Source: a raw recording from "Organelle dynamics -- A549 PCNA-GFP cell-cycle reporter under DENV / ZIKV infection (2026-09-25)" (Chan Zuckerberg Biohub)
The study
Live A549 human lung adenocarcinoma cells, endogenously tagged with PCNA-GFP (a reporter of S-phase DNA replication foci), were left uninfected or infected with Dengue or Zika virus at MOI 5. They were seeded at 70,000 cells per well and imaged in 3D on a combined label-free and light-sheet microscope.

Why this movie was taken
It is one of 33 fields filmed in the Zika well; 33 fields each were also filmed in one uninfected and one Dengue well, so the conditions can be compared. Fields of a well may overlap and are not independent replicates. Nobody chose this field for what it shows. Left panel: PCNA-GFP (white), a projection that may not span the cells' whole depth, shown reduced in size with gamma 0.55 and fixed contrast; the brightest parts can saturate. Right panel: label-free phase of the same field, one plane. No channel reports which cells are infected. 91 frames, 30 min apart, from 3 h to 48 h after infection; virus was added before filming began. 0.227 µm per pixel. Bleaching, drift and focus are not corrected.

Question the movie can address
Over 3 to 48 h after exposure to Zika virus, what, if anything, changes in the PCNA-GFP signal and in the number, shape and behaviour of the cells?

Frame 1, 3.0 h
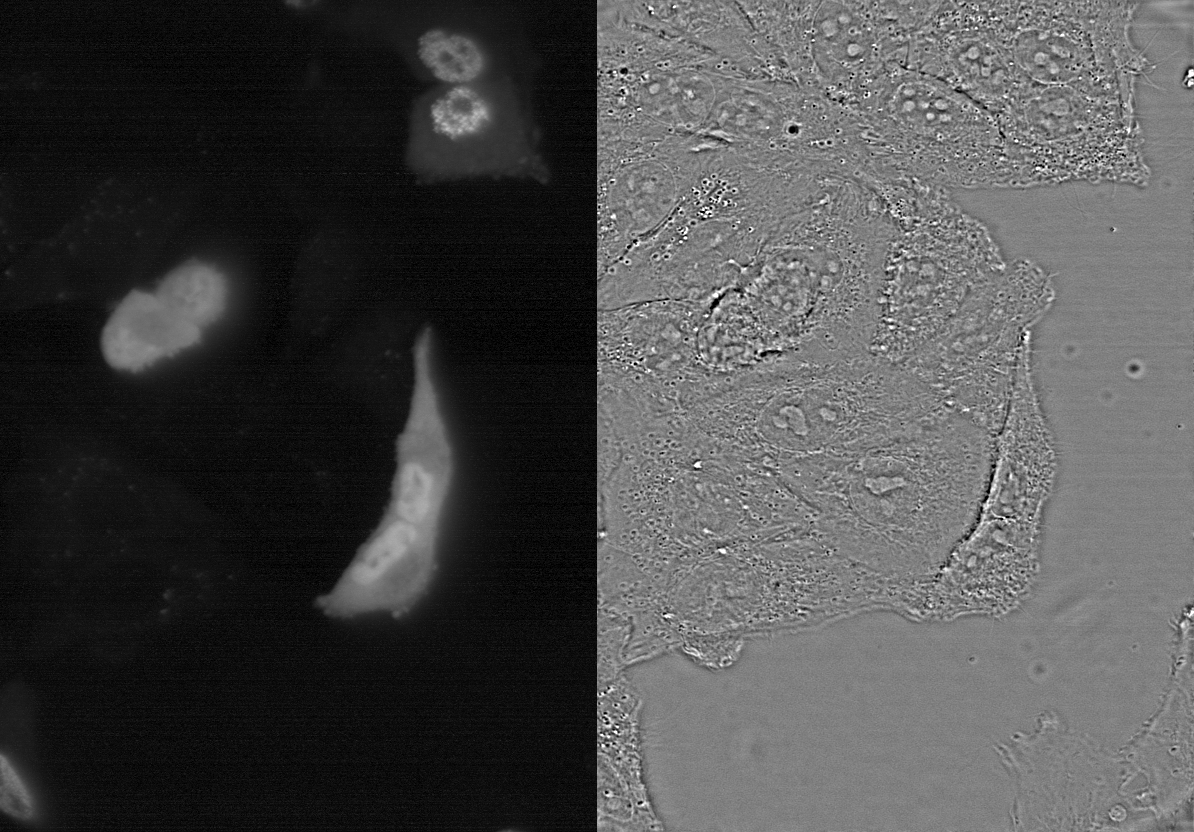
These A549 cells, a human lung adenocarcinoma line, form a flat epithelial island with a free edge. PCNA is the ring-shaped clamp that tethers DNA polymerase to its template. Outside S phase it is spread through the nucleus, and during S phase it gathers at replication sites, so the GFP tag reports where and when a cell copies its DNA. Zika virus, a positive-strand RNA flavivirus, is known to replicate in the cytoplasm on remodelled ER membranes. The movie asks whether exposure alters the host cell cycle, shape or survival.

At 3 h the island looks healthy: cells are spread and in contact, with smooth nuclei, distinct nucleoli and thin lamellae at the edge. Known flavivirus timing puts this at entry and early translation, and nothing here shows which cells are infected. Only a few cells carry bright PCNA-GFP, so the replication readout covers a minority. Two neighbouring nuclei near the upper margin hold PCNA in many foci that fill the nucleus but spare the nucleoli, coarser in the lower one, so both are in S phase, probably in its first half. Two elongated PCNA-bright cells lie end to end along the free edge, with a cell border between their nuclei; their diffuse nuclear PCNA spares the nucleoli, fitting G1 or G2, and their cytoplasm carries marked signal. A bright, thick, closely apposed pair within the island may be recently divided daughters.

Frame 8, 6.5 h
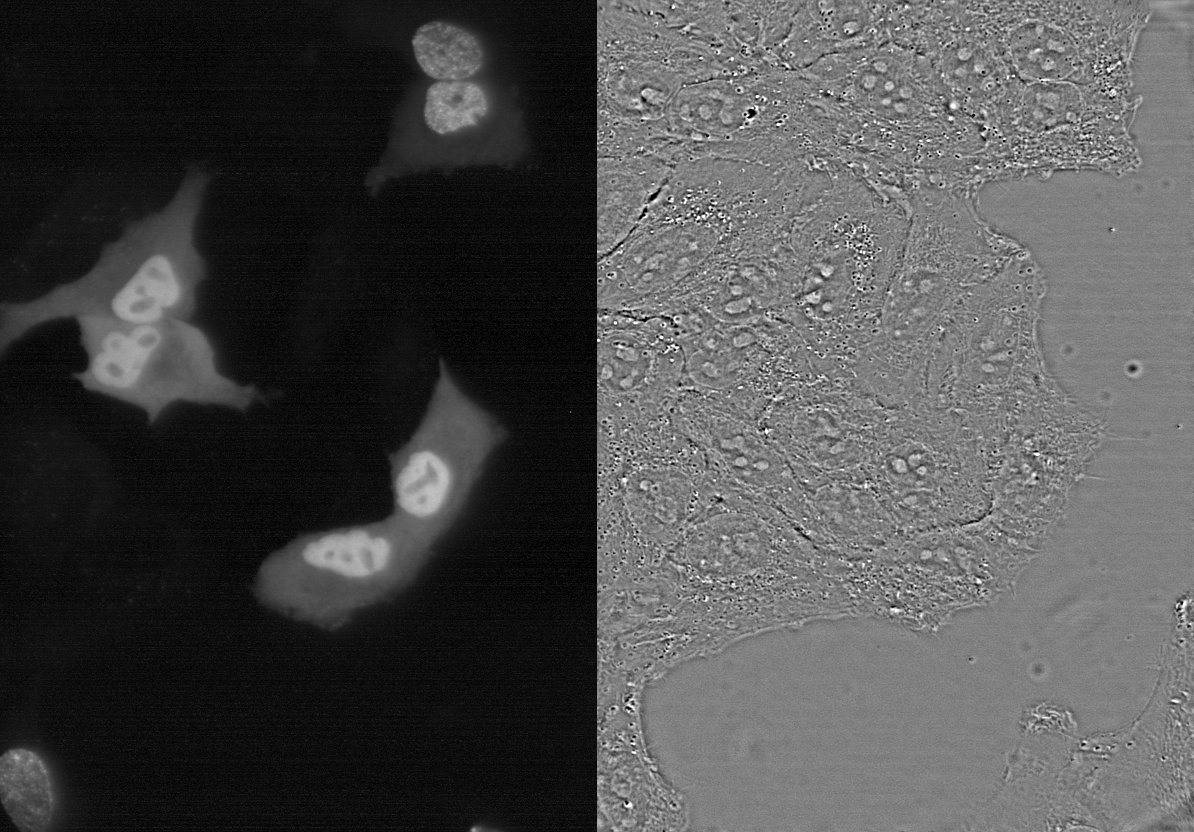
The island keeps proliferating and spreading, with no visible damage at 6.5 h. The bright, thick pair has flattened: protrusions appeared by 3.5 h, and the cells now form two spread neighbours with PCNA enriched in their nuclei and excluded from large nucleoli. Rapid re-adhesion and nuclear rebuilding support the idea of newly divided daughters entering G1, although division itself preceded filming. Two adjoining PCNA-dim cells in the island's interior divide in succession: one contracts at 4 h around what looks like a chromosome plate, the next at 4.5 h around another, each held by fine retraction fibres. Flat cells with rebuilt nucleoli occupy their place by 5.5 h, so mitosis continues here too.

The two edge cells spread and their nuclei move apart, with a waist between them. Their diffuse nuclear PCNA shows no replication foci.

The two S-phase nuclei still hold PCNA foci, so replication persists; the lower one's coarse ring has given way to a more even pattern, probably as different chromatin replicates. None of this points to a viral effect yet.

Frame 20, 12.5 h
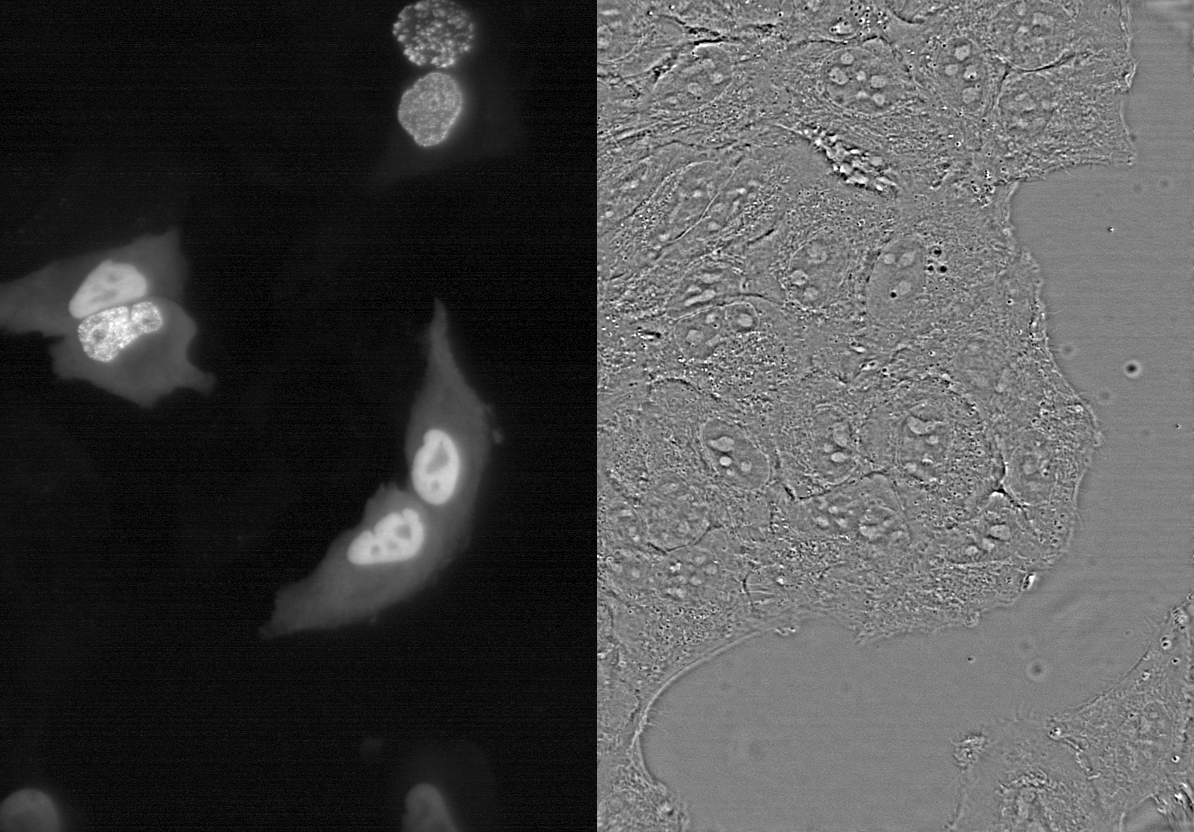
Replication is switching on and off cell by cell, so the cycle is still running at 12.5 h. In the presumed daughter pair, the lower nucleus stays diffuse through 8 h, then PCNA gathers abruptly into bright foci by 8.5 h, indicating S-phase entry. These foci spread through the nucleus and remain at 12.5 h. Its sister is still diffuse, so the two probably differ in G1 length.

The upper-margin nuclei still replicate at least 9.5 h on: the uppermost now has coarse, separate foci, suggesting later-replicating chromatin, the lower one many fine ones. The lower-corner nucleus passed through the same coarse pattern and lost it between 11.5 and 12 h, fitting entry into G2.

PCNA-dim cells divide as well. Cells beside the lower free edge contract on retraction fibres at 8–8.5 h and re-spread by 9 h. An interior cell rounds at 9.5 h, blebs at 10 h, and paired nuclei lie there afterwards. Nearby, a granular ridge along a cell border that has been present since about 4 h thickens after 10.5 h; overlapping, ruffled cell margins explain it better than a dying cell. The edge cells' nuclei came back together without foci, still in G1 or G2.

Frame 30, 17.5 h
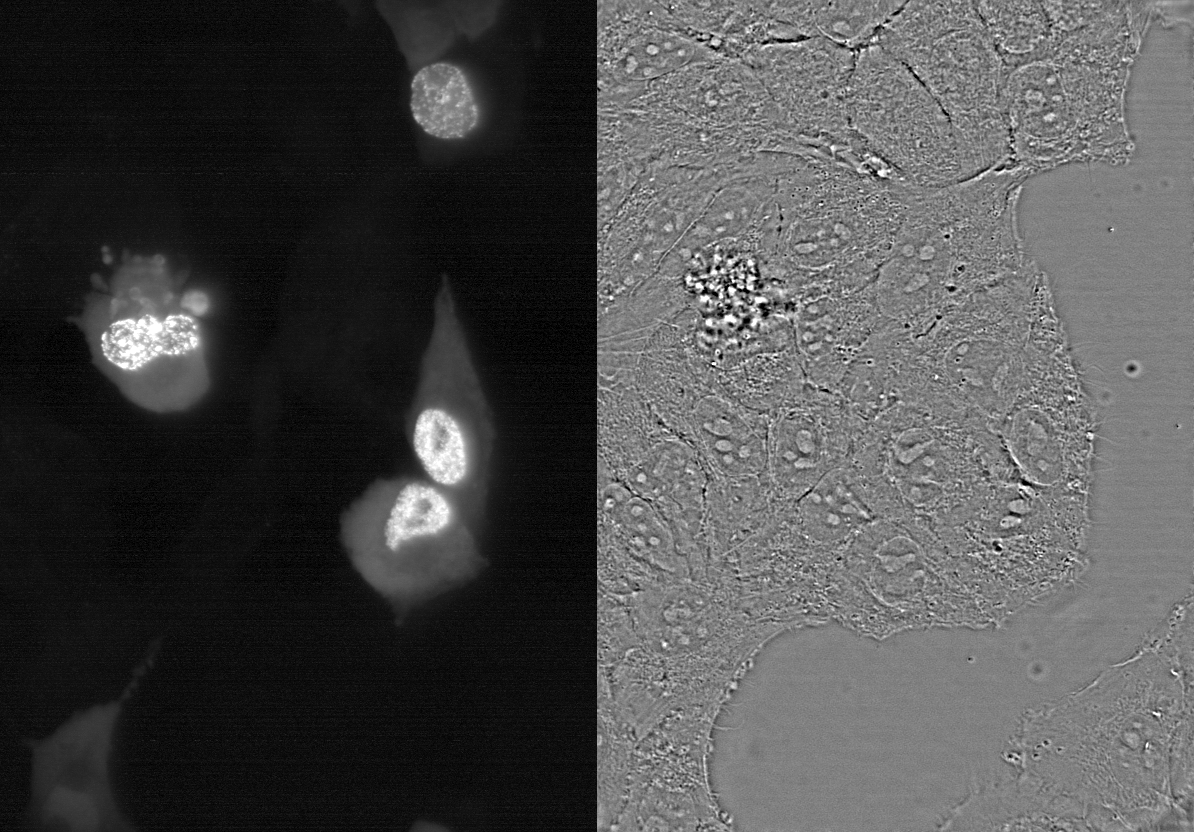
Replication, division and death now separate neighbouring cells. At the edge, PCNA gathers into foci in one nucleus between 13.5 and 14 h, but in its neighbour only between 15 and 15.5 h, so the two cells keep separate cycles. The lower-corner cell, about 2.5 h after losing its foci, rounds at 14.5 h with PCNA released throughout; a blebbed, re-spreading cell with nuclear PCNA follows by 15.5 h, fitting division.

In the interior pair, the sister that had shown no foci dies: intact at 16.5 h, by 17 h its nucleus has broken into PCNA-positive globules, blebs form and its body is coarsely granular. Such abrupt fragmentation suggests apoptosis, although no caspase or membrane marker confirms it. The adjoining sister is still replicating nine hours after S-phase entry.

The uppermost nucleus lost its foci by 13.5 h, apart from a few late spots, fitting G2; a cell there rounds at 16–16.5 h and two dim PCNA-positive areas follow, probably daughters. Its neighbour still carries foci after at least 14.5 h, perhaps reflecting slow replication. Zika could contribute to the death or slowing, but one death and one slow nucleus cannot show it.

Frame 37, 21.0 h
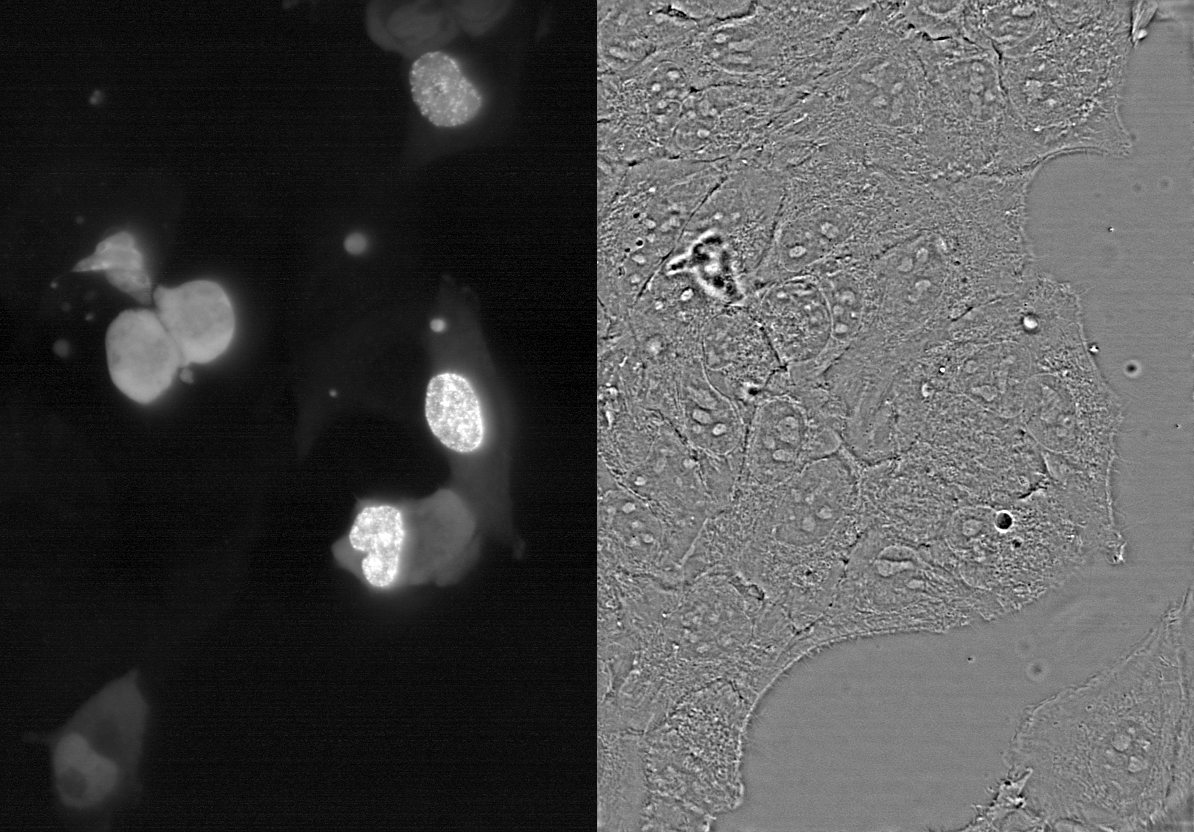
The surviving sister finishes copying its genome and divides beside its dead twin. Its PCNA sits in coarse foci at 18.5 h, then thins by 19 h to a few spots, many at the nuclear edge, as late-replicating chromatin finishes, and is diffuse at 19.5 h. By 20 h the cell is round with PCNA spread throughout, showing that the nuclear envelope has broken down, and two daughters are present by 20.5 h. S phase therefore took about 10.5–11.5 h and G2 no more than an hour, unusually brief. Its daughters' PCNA remains diffuse, with no nuclear enrichment yet.

The dead twin shrinks into a compact, angular remnant; nearby PCNA-positive bodies are probably its fragments.

Two PCNA-dim cells near the upper margin round at 18 h and another near the edge at 20.5 h, suggesting continued mitosis. Both edge cells keep replicating; the lower one's nucleus is deeply lobed, but it was already so before it entered S phase. The upper-margin nucleus has kept its foci for at least 18 h, so slow replication or DNA repair is possible. Any viral slowing is not uniform.

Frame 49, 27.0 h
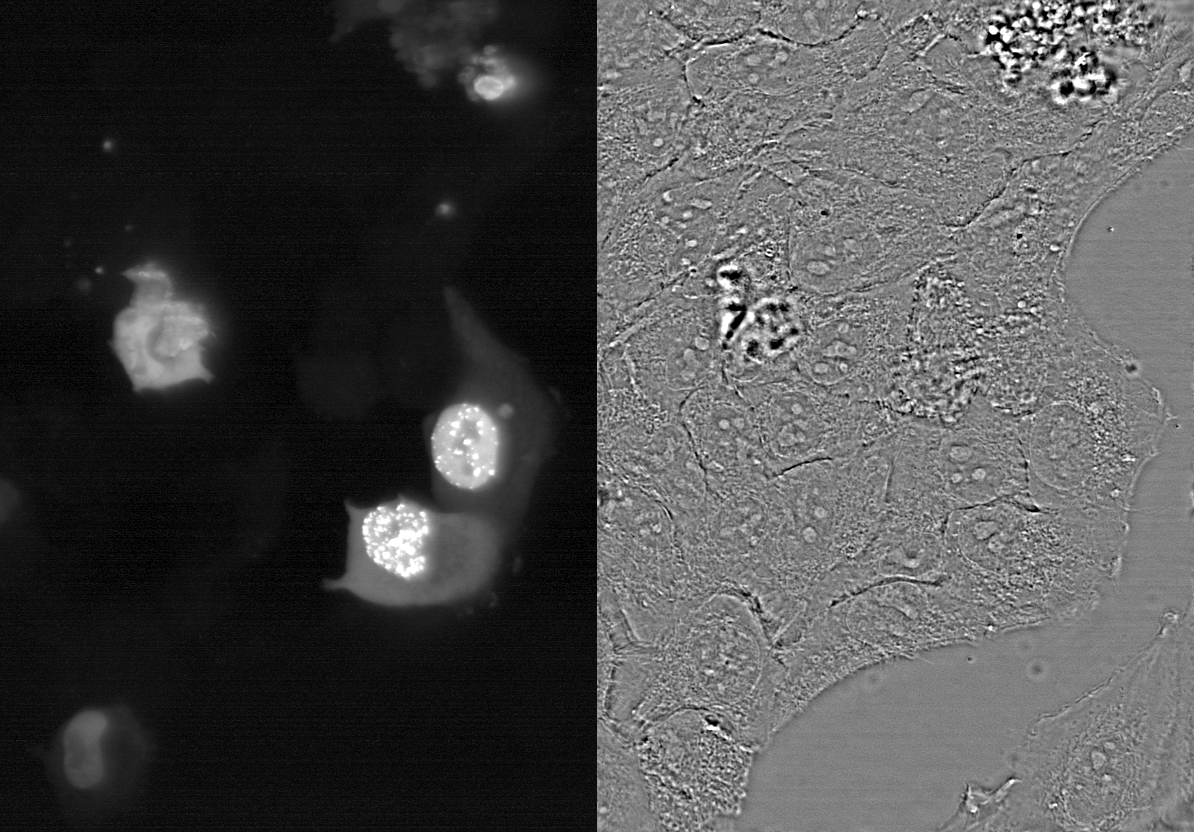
Death reaches several PCNA-bright cells while the edge pair keeps replicating and PCNA-dim cells keep dividing. The upper-margin nucleus, in foci for at least 20 h, indents and shows weaker foci by 22–23.5 h; at 24 h its PCNA has collapsed into a compact mass and the cell has turned coarsely granular. The two dim PCNA-positive cells beside it, probably daughters, become lumpy by 27 h, suggesting they die too. One new interior daughter blebs by 24.5 h, only about 4 h after division; its sister is compact and angular by 27 h, with a round PCNA-poor centre, probably a nucleus that has not re-imported PCNA.

A PCNA-dim cell near the free edge rounds at 23.5 h, forms two blebbing, granular cells at 24–24.5 h and is flat again by 26.5 h, fitting division rather than death. A neighbour rounds around a chromosome plate at 26.5 h.

The upper edge nucleus passes from fine foci to coarse ones at 26 h, then a few spots over diffuse PCNA at 27 h, as late-replicating chromatin finishes; its neighbour lags slightly, supporting separate cycles. The timing fits known Zika cytopathic effects. Uninfected fields filmed the same way show little death by this time, which weakens phototoxicity as the explanation.

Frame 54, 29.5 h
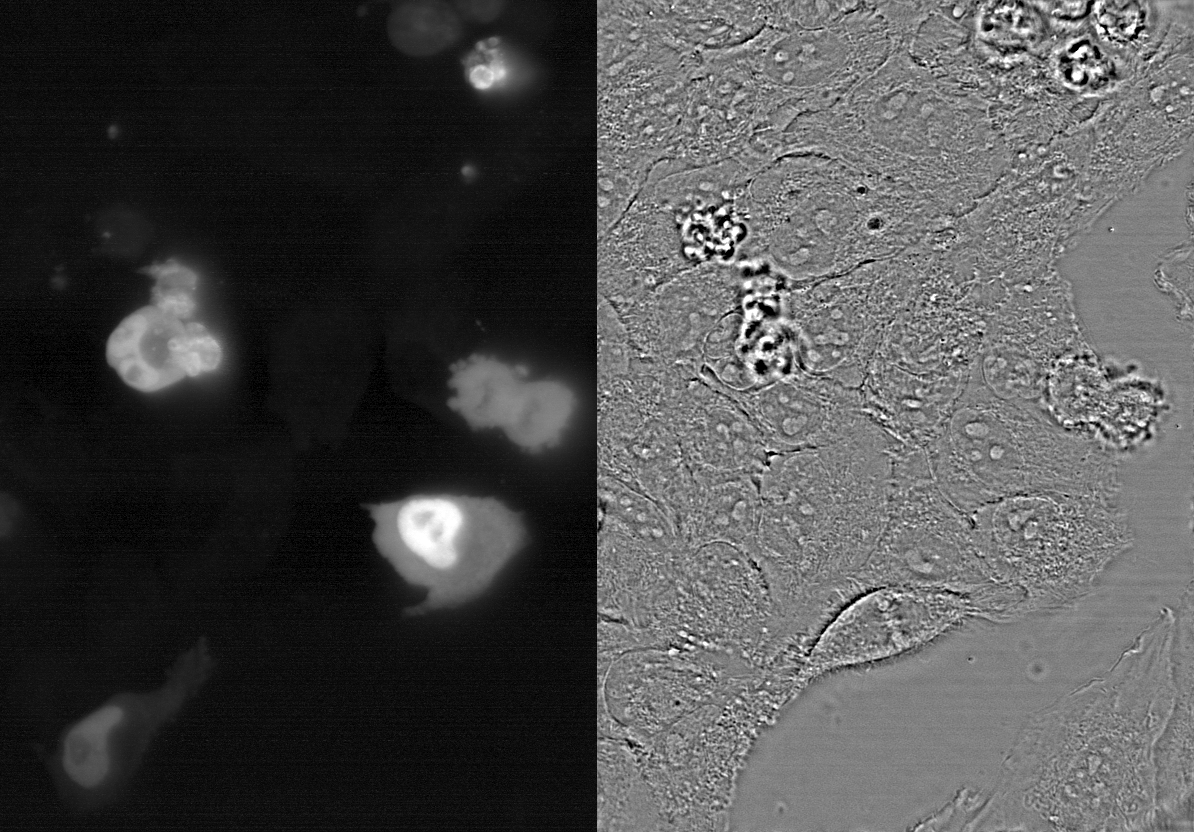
The island is dividing and dying at once, and the edge pair shows normal cycle completion. The upper nucleus loses its last PCNA foci by 27.5 h and its neighbour by 28 h, so both finish replication, after about 13–14 h and 12–13 h in S phase, and enter G2. The upper cell rounds alone by 29 h, with PCNA spread throughout except for a dark band, probably the metaphase plate. By 29.5 h it is two-lobed with surface blebs, which fits anaphase or cytokinesis better than apoptosis. Its neighbour remains in interphase, so these are two cells. The upper cell's G2 lasted about 1–2 h, again short.

A PCNA-dim cell at the lower free edge has rounded around what looks like a chromosome plate, and another rounded briefly at 28 h. Meanwhile an interior PCNA-dim cell turns granular at 28.5 h and compacts by 29 h, probably dying. The granular pair left by the 26.5 h mitosis near the free edge smooths out into flat cells with visible nucleoli, as daughters do when they re-spread.

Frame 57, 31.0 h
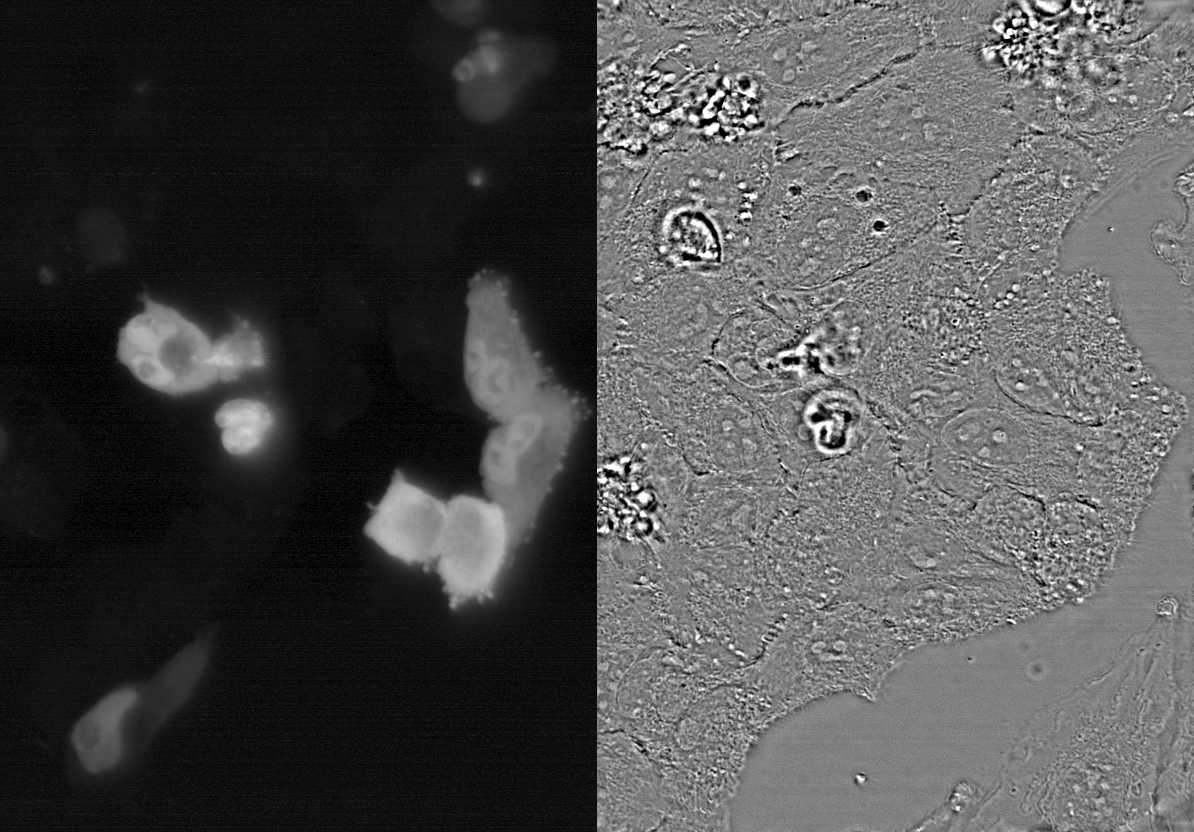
The edge pair completes two separate divisions within about an hour of each other. The blebbed upper cell was in cytokinesis: it yields two daughters by 30 h, which spread as nuclei with nucleoli take shape by 31 h. Its neighbour is still in G2 at 29.5 h, rounds by 30 h with PCNA released throughout the cell, and is two spheres by 30.5 h. Those daughters are already flattening at 31 h. Their nuclear areas remain dimmer than the cytoplasm, probably because the rebuilt nuclei have not yet re-imported PCNA.

The plate-bearing PCNA-dim cell is flat by 30 h, probably after dividing. A PCNA-dim interior cell becomes blebbed and two-lobed at 30.5 h, then flattens by 31 h, so brief granularity can mean cytokinesis rather than death. New granular bodies in the island's interior therefore remain ambiguous.

The compact interior daughter keeps changing shape without fragmenting, so it may be alive; a two-lobed body, probably debris from its sister, separates from it. Zika exposure has clearly not stopped mitosis in this field.

